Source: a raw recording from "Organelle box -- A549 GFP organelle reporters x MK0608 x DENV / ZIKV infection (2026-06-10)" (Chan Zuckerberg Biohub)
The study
Live A549 human lung adenocarcinoma cells carrying a GFP organelle marker and an mCherry virus reporter are imaged with or without infection, in the antiviral MK-0608 (a chemical inhibitor of viral genome replication) or its solvent DMSO.

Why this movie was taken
It is one of 15 fields of the dengue-infected, 30 µM MK-0608 arm; comparison arms are infected with DMSO, uninfected with MK-0608 and uninfected with DMSO. Fields of one well may overlap and are not independent replicates. Top left: GFP-G3BP1, a stress granule marker. Top right: label-free phase, one plane. Bottom left: mCherry pAL40, a dengue infection sensor; from general knowledge, not the record, such sensors are anchored in the endoplasmic reticulum and move into the nucleus once cut by the viral protease. Bottom right: merge, GFP green, mCherry magenta. Four frames, at 0, 6, 12 and 18 h after the first; filming began a few hours after virus was added, dose not given. 0.352 µm per pixel. Spinning-disk confocal; GFP is a maximum projection that may not span the whole cell depth. Contrast is fixed, gamma 0.7, and the brightest parts can saturate. Bleaching, drift and focus are uncorrected; cells can move, divide or detach unseen between frames.

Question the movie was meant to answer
In dengue-infected cells given MK-0608, do the distribution and brightness of G3BP1 and of the sensor, or the look of the cells, change over 18 h, and in which cells?

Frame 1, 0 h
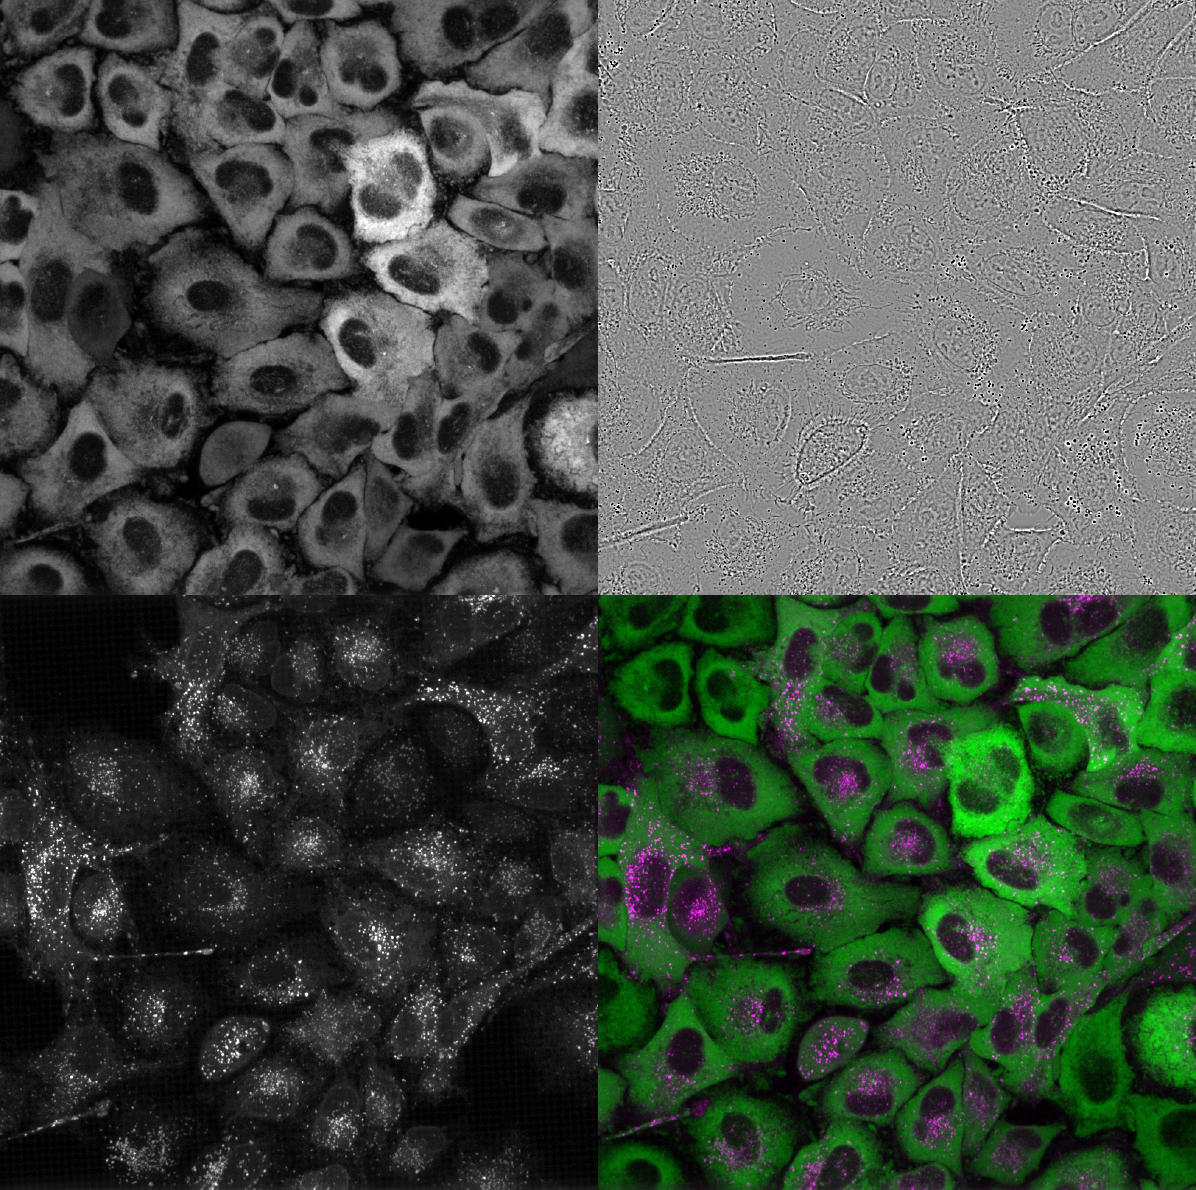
These A549 cells carry two reporters relevant to infection. G3BP1 is an RNA-binding protein that is normally spread through the cytosol; when stress stalls translation and releases mRNA from ribosomes, it condenses with that mRNA into stress granules. Dengue virus translates and copies its RNA on ER membranes, and in other work infected cells resist granule assembly even under arsenite (PMC6613768). The sensor should stay at the ER until viral protease cuts it and its mCherry moves into the nucleus, as in a published reporter of this design (PMC9640912). MK-0608, a nucleoside inhibitor of the viral polymerase, should limit RNA copying and so the supply of new protease, although incoming genomes can still be translated.

At this point the layer looks largely unstressed and shows no clear sensor activation. G3BP1 fills the cytoplasm and spares most nuclei, with only small, sparse foci; the brighter neighbouring cells probably just express more of it. The sensor forms a faint cytoplasmic haze, thin rims around many nuclei, as expected for an ER membrane protein in the nuclear envelope, and many perinuclear puncta, perhaps aggregates or lysosomal material. Nuclei are on average no brighter than the haze around them, as in uninfected fields. Several cells, including a group at one corner, have almost no sensor and so cannot report infection. Most cells are flat and closely packed, but one compact, lens-shaped cell has sharp phase edges and G3BP1 across its whole body; it may be entering mitosis with its nuclear envelope lost, or be thicker or poorly attached. Unfilled nuclei cannot separate uninfected cells from early or drug-blocked infection.

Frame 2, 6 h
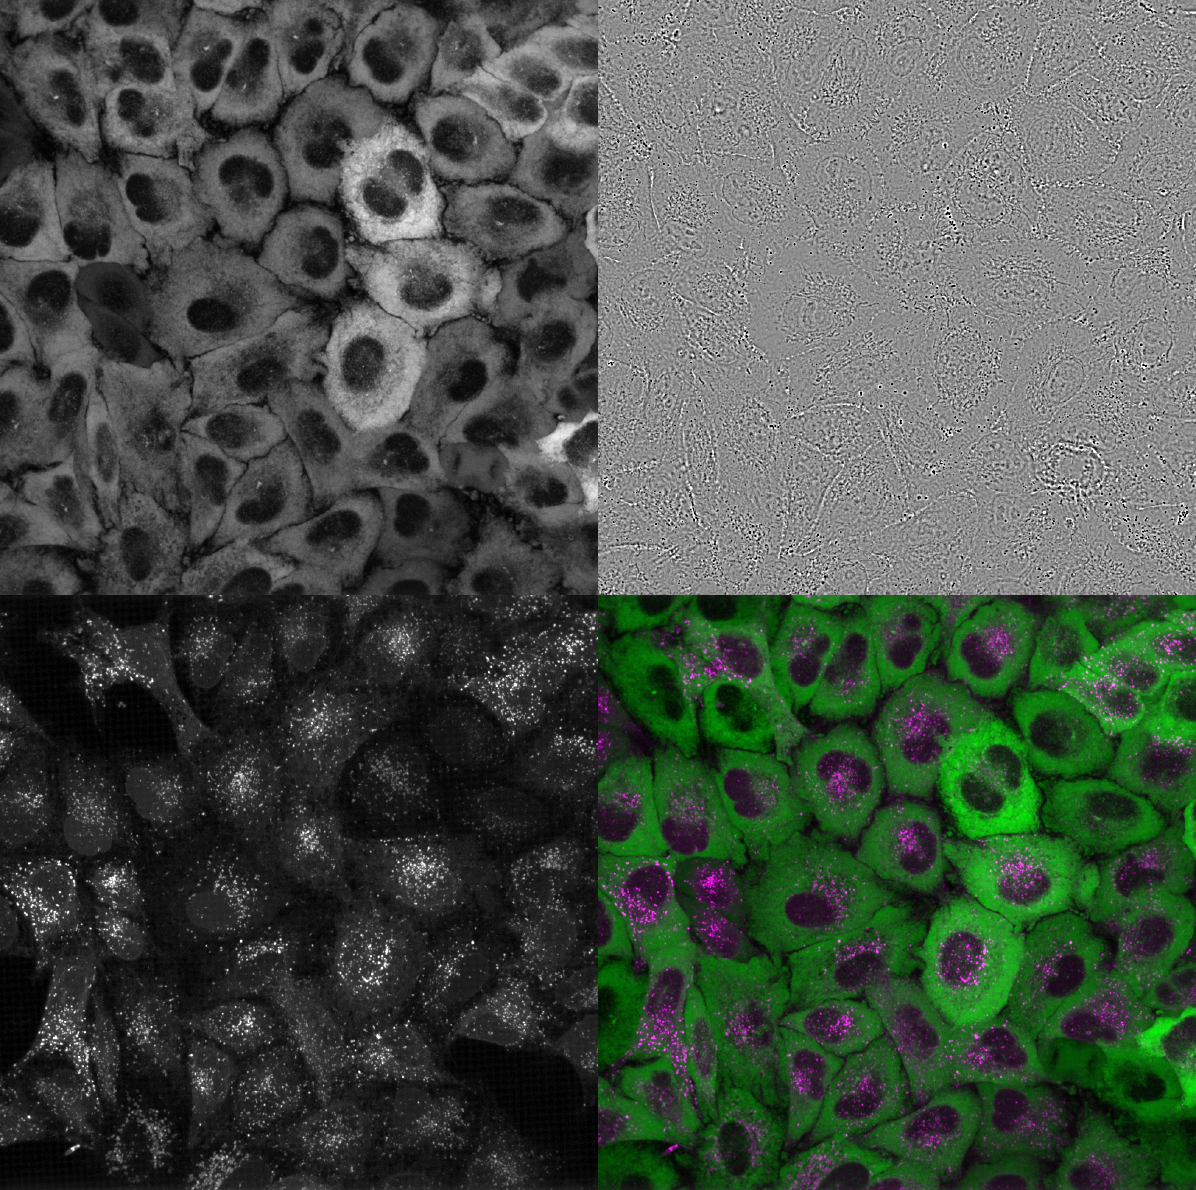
The layer stays unstressed and keeps proliferating, with a first hint that the sensor is moving in some cells. G3BP1 remains dispersed in the cytosol without stress granules, and the same group of neighbours stays bright, supporting a stable difference in expression. Cells have spread into most gaps. One is in anaphase: two parallel chromosome plates exclude G3BP1 inside a rounded, phase-sharp body. A dim cell near one edge is now a dim pair, probably its daughters. The lens-shaped cell cannot be traced with confidence.

Perinuclear sensor puncta persist, but several nuclei now look like faint, evenly filled ovals, slightly brighter than the cytoplasm around them. About a quarter of the nuclei that could be outlined exceed a level that roughly one in eight reaches in uninfected fields at this time, with or without the drug, so background cleavage is an unlikely full explanation. This could be early release of mCherry by protease made from incoming genomes, which MK-0608 would not directly block; in any single cell, a change in focus or thickness would look similar. Infected fields without the drug are already further along, with two-fifths to half of nuclei at least twice as bright as their surroundings, against almost none here. The signal is too weak to call individual cells infected, and sensor-poor cells remain uninformative.

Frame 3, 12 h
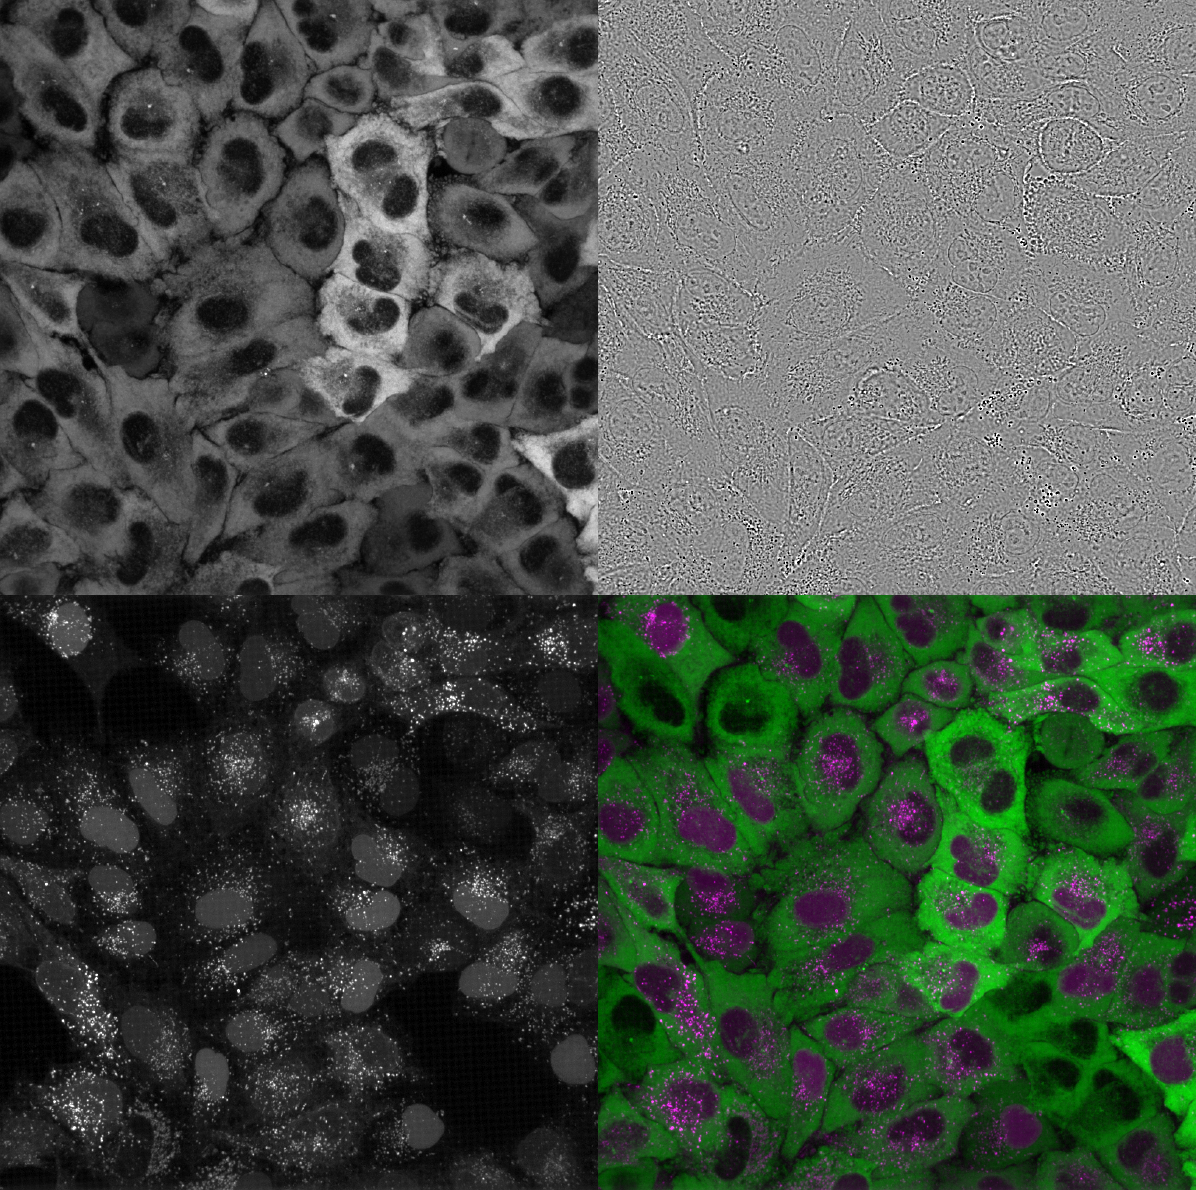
The sensor's mCherry is now collecting in nuclei across much of the layer. About a third of the nuclei that could be outlined are at least twice as bright as their surrounding cytoplasm, smooth and filled, while perinuclear puncta persist. This strengthens the 6 h hint and makes focus or thickness an unlikely sole cause. Even the brightest G3BP1 cell, which has two nuclei and little sensor, now shows both nuclei faintly filled above a darker cytoplasm. Cells without measurable sensor stay dark and uninformative.

Protease made from incoming genomes, or replication that escapes MK-0608, could be cutting the sensor, with freed mCherry building up over hours. Slow background cleavage is unlikely to explain it, because an uninfected field in the same drug shows fewer than one nucleus in ten at this level. Infected fields without the drug had reached or passed this state at 6 h, so the drug probably delays release; those fields come from only one well.

G3BP1 remains dispersed, with only isolated small foci, so no stress granule response accompanies the nuclear signal. Proliferation continues: one rounded cell carries a metaphase plate that excludes G3BP1, and the two other bright G3BP1 neighbours are now probably four, suggesting each divided unseen. These four have mCherry-filled nuclei; the cells show no obvious damage.

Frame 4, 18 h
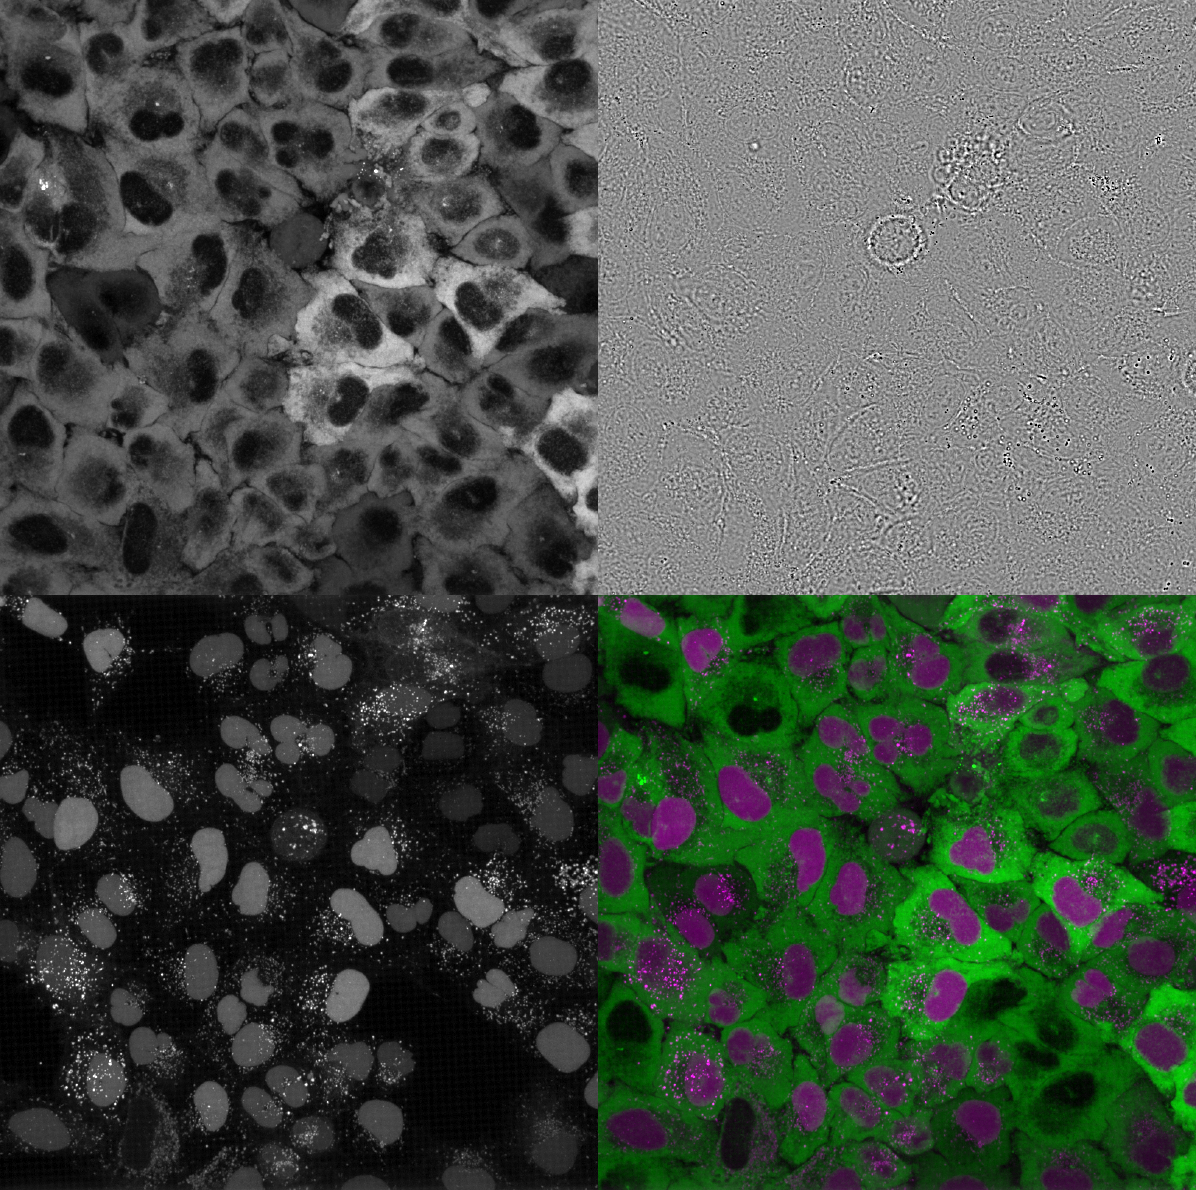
Nuclear mCherry keeps accumulating as the cytoplasmic pool of sensor drains, while most of the layer stays intact. About two-thirds of outlined nuclei are now at least twice as bright as their surroundings, strongly so in several high-G3BP1 cells, and the haze around nuclei has fallen to about half; uninfected fields keep theirs. Cleavage has therefore probably used up much of the ER-held sensor. One cell near the lower edge keeps sensor in its cytoplasm around a dark, elongated nucleus, showing that release is not universal and fitting uneven infection. MK-0608 has not stopped the signal, but infected fields without it had reached a similar or greater share of filled nuclei by 12 h, consistent with a delay of about one 6 h interval.

The brightest G3BP1 cell is gone as an intact cell. Blebbed debris with bright G3BP1 fragments lies where it was, with two weakly mCherry-filled ovals that are probably its nuclei, so it probably died. Its nuclei had begun to fill by 12 h, but one death cannot be tied to infection. The metaphase cell has been replaced by two small neighbours, probably its daughters. Beside the debris, a rounded cell has mCherry spread throughout, as expected after nuclear envelope breakdown in mitosis, but early death is possible.

One cell at the edge of the view gains a tight clump of G3BP1 next to mCherry-filled nuclei. Elsewhere G3BP1 remains dispersed, whereas in infected fields without the drug many cells now hold bright G3BP1 granules.

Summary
Dengue translates and copies its RNA on ER membranes. Viral protease should cut the ER-anchored sensor, sending its mCherry into the nucleus, while MK-0608 should limit RNA copying and so the supply of new protease. At 0 h, these A549 cells held sensor in cytoplasmic haze, nuclear rims and perinuclear puncta, with nuclei no brighter than the haze. Several nuclei filled faintly by 6 h, about a third clearly by 12 h and about two-thirds by 18 h, when the cytoplasmic haze had halved, consistent with continuing cleavage that drains the ER pool. Uninfected fields, with or without drug, showed neither change, so viral protease is the likely cause. It could come from incoming genomes or from replication escaping the drug.

G3BP1 stayed mostly dispersed throughout, so no widespread stress granule response accompanied this change. At 18 h one cell at the edge of the view formed a tight G3BP1 clump. The layer closed most gaps and kept proliferating: one cell was in anaphase at 6 h, another in metaphase at 12 h. By 18 h the brightest G3BP1 cell had left blebbed debris, probably by dying, while most other cells looked intact.

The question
Yes, for the sensor. Comparing 0 with 12 and 18 h shows mCherry filling the nuclei of most sensor-expressing cells, including the bright G3BP1 neighbours, and faintly even in cells with little sensor. A cell near the lower edge keeps a dark nucleus, and cells with no measurable sensor cannot report. G3BP1 shows no general redistribution or brightening; the exceptions are the 18 h clump and fragments in debris. Bright and dim cells mostly reflect stable differences in expression. Cell appearance changes mainly through crowding and division, plus one probable death.

Other fields help to assign these changes. A second field of this well follows almost the same sensor course. Two infected DMSO fields fill nuclei about one 6 h interval sooner, and many of their cells hold bright G3BP1 granules by 18 h, against only a few cells in the drug-treated fields. MK-0608 therefore appears to delay sensor cleavage and limit granule formation without preventing cleavage. Each infected arm was checked in one well, so well-to-well variation or unequal virus dose remains possible.

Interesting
1. The cytoplasmic haze drains as nuclei fill, but many puncta remain, and similar puncta occur in uninfected cells. Puncta may hold sensor that protease cannot reach, such as aggregates or lysosomal material. Confidence is moderate for the pattern and low for the cause. Lysosomal staining, tracking single cells and a cleavage-resistant sensor would test this.

2. The lower-edge cell appears traceable from 6 to 18 h, its nucleus unchanged in mCherry while neighbours convert. It may be uninfected, restrict viral translation, carry a defective sensor, or hold most of its sensor in puncta with little left to cut. The persistence is fairly clear, the cause unknown. Staining this cell for viral RNA and protease after filming would separate these.

3. The brightest G3BP1 cell kept two nuclei through 12 h without visibly dividing, while its bright neighbours probably divided; by 18 h it had probably died, after its nuclei had begun to fill with mCherry. Tetraploid arrest, high G3BP1, drug or infection could contribute. One cell makes any link weak. Faster imaging with DNA and caspase reporters across all arms, comparing binucleate cells over a range of G3BP1 levels, would test it.

